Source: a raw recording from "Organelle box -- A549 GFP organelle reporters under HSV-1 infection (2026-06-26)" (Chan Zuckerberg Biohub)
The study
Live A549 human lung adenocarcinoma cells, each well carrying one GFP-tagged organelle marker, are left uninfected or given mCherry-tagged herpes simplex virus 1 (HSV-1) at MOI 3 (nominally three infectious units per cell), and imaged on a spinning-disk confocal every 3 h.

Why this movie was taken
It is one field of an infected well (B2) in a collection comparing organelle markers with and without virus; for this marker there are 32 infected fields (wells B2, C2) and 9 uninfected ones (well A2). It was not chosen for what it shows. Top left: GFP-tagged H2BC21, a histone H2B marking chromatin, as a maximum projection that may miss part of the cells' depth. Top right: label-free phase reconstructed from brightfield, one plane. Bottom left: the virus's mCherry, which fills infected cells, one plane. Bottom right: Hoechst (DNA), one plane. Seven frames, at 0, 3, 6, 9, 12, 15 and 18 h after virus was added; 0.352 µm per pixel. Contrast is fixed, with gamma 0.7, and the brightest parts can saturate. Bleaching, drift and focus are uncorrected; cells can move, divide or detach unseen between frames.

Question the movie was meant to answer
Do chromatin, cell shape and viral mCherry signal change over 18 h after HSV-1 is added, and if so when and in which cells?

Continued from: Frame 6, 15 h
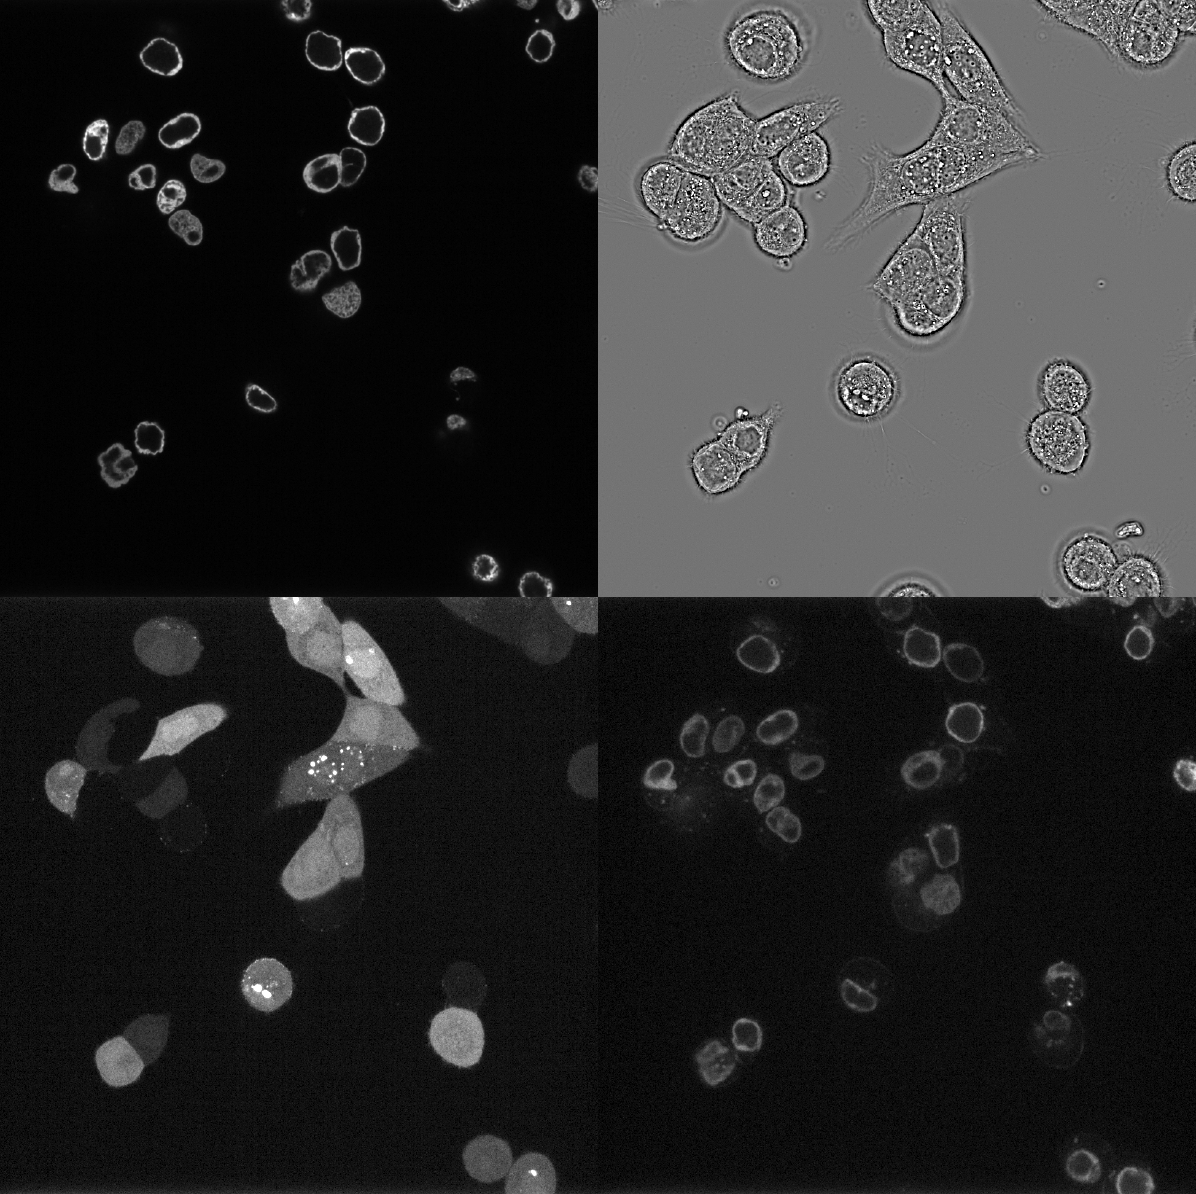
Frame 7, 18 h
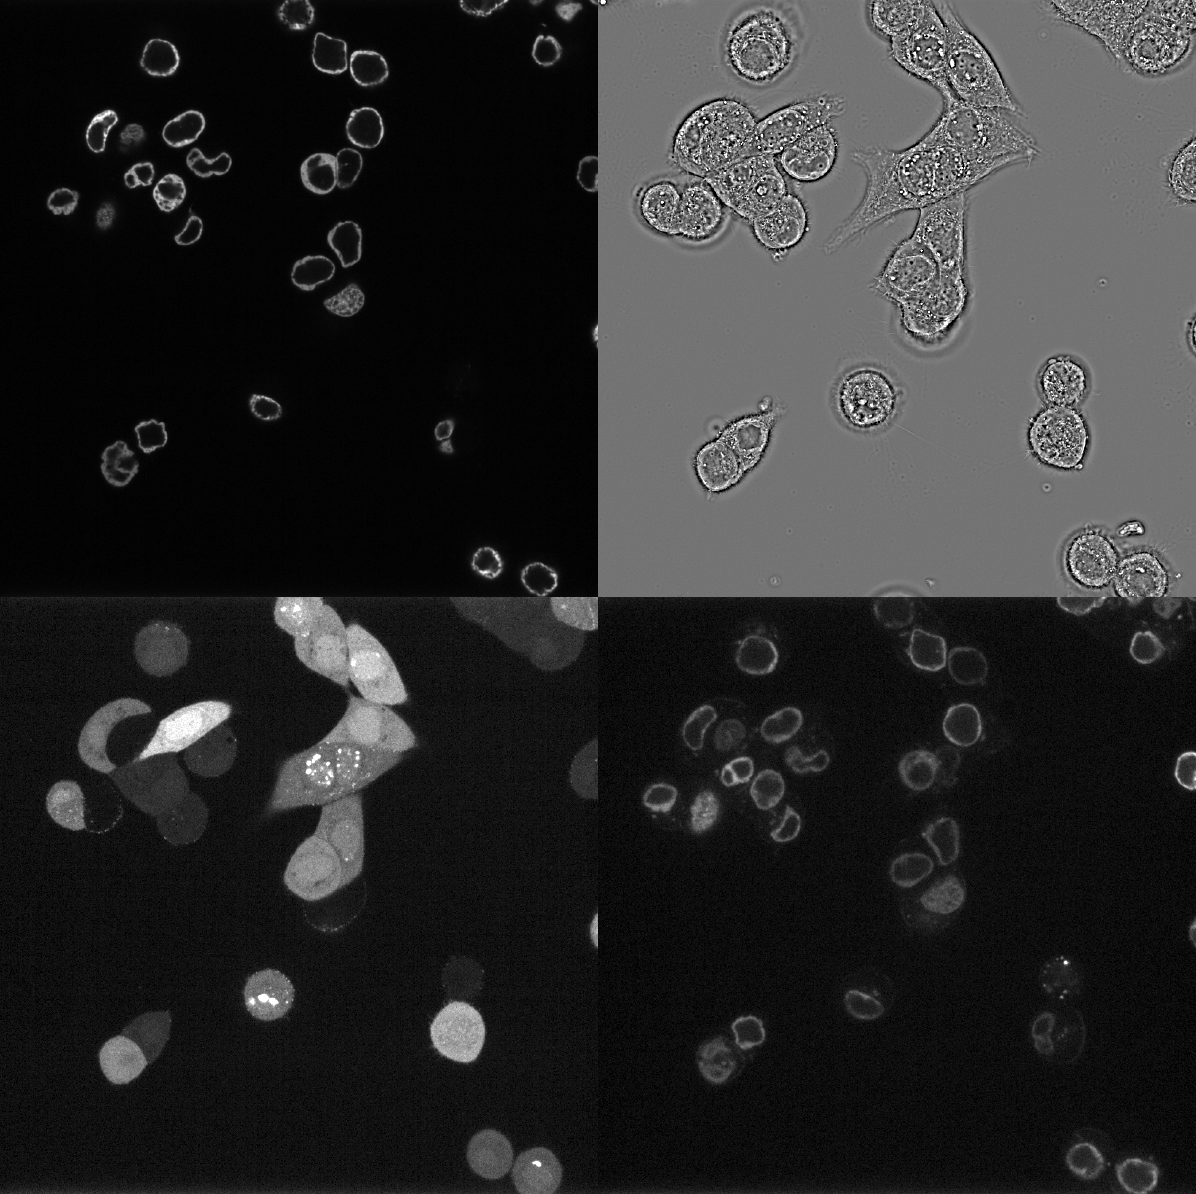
The virus is now converting most of the remaining island nuclei. Two rounded island cells whose nuclei were only starting to open at 15 h now have folded or crescent-shaped H2B rims with matching Hoechst rims and faint mCherry. One carried peripheral puncta at 15 h, but its interior already had a trace of mCherry then, so attached virus cannot be shown to precede expression, and the case for local spread rests mainly on clustering. The crescent-shaped cell brightens about fivefold, and the elongated cell begins to saturate.

Two cells show little or no interior mCherry despite more prominent edge puncta. In the central group, the one with a slowly rising haze keeps a coarsened nucleus. The other, beside the compact cell, now shows a textured Hoechst nucleus, so it was probably out of focus at 15 h rather than dying. The cell enclosed by the crescent has at most a haze, which its bright neighbours could supply.

In the strand's spread cell, puncta cluster over two nuclei, making nuclear or perinuclear aggregates more likely than scattered vesicles. Most brightly infected cells keep intact rims, and the compact cell beside the island has regained one. In the lower right pair, the bright lower cell has a small two-lobed rim rather than bare clumps. Its dim upper partner has lost visible H2B and retains only Hoechst specks, yet keeps its outline and mCherry, so it may be dead or its nucleus out of focus.

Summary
HSV-1 turns the A549 nucleus into a virus factory: as viral DNA replicates, expanding compartments probably displace host chromatin, while viral gene expression fills the cell with mCherry. At 0 h, nuclei have interphase texture and no mCherry. By 3 h, H2B has opened around dark interiors in five cells, and the same five show the first haze of mCherry. By 6 h, several nuclei are thin rims around nearly empty interiors, and Hoechst shows that DNA moves with histone. The strand above the central group converts between 6 and 9 h. The island follows from 12 to 18 h, its first positive cell brightening nearly to saturation. This delay fits local spread or slow primary infection. Cells retract from 3 h, many before they show mCherry, but rounding is reversible: one strand cell respreads while expressing it. Most bright cells keep an intact rim at 18 h; one nucleus that looked condensed at 12 h regains its rim, and visible H2B is lost in only one dim cell. A few cells still lack clear interior mCherry.

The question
Largely answered. Chromatin and mCherry clearly change: hollowing and faint mCherry begin at 3 h in five cells, are unmistakable at 6 h, spread through the strand by 9 h, enter the island at 12 h and reach most cells by 18 h. Nuclei with a large cavity rise from none at 0 h to about four in five at 18 h, against 0–3% in two uninfected fields, which also show no cell-filling mCherry. Cell shape changes too: cover falls from about 59% to 37% of the field, while the uninfected fields rise from 59% to 83% and 68% to 93%, and their nuclei nearly double in number, as these stay near 30. Two other infected fields also hollow, retract and fail to gain nuclei. Retraction therefore belongs to the infected wells, but it does not follow mCherry cell by cell, and two cells were already rounded at 0 h. One uninfected well is a thin control, and individual mitotic defects or deaths cannot be assigned to virus. Three-hour gaps blur the order of events, single planes can miss nuclei or dim signal, and primary infection cannot be separated from spread.

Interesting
1. Chromatin change and mCherry do not start in a fixed order. At 3 h they coincide in five cells. The lower right cell at 6 h and an island cell at 9 h have an opened nucleus without clear mCherry, then light up within 3 h; the crescent-shaped cell has a trace of mCherry at 12 h while its nucleus is still textured. Moderate confidence; detection limits and enlarged nucleoli could explain some cases. Image every 15–30 min, stain ICP4 and ICP8, and block viral DNA synthesis with phosphonoacetic acid.

2. Two holdout cells touching bright cells show mCherry puncta along their edges that become more prominent between 15 and 18 h. These may be attached virus or vesicles from neighbours, in cells slow to become infected; one has carried a faint haze since 12 h. Low to moderate confidence. Stain capsid and glycoprotein, and add neutralising antibody after entry; direct cell-to-cell spread may resist it.

3. In the isolated pair, the upper cell hollows and lights up first, and at 6 h it is about three times brighter than the lower. It then levels off, while the lower, hollow by 6 h, overtakes it by 9 h and ends three to four times brighter. Hollowing early may therefore not set expression level; genome number or host shutdown might. Moderate confidence, barring an unseen swap. Track pairs in three dimensions and count genomes by FISH.

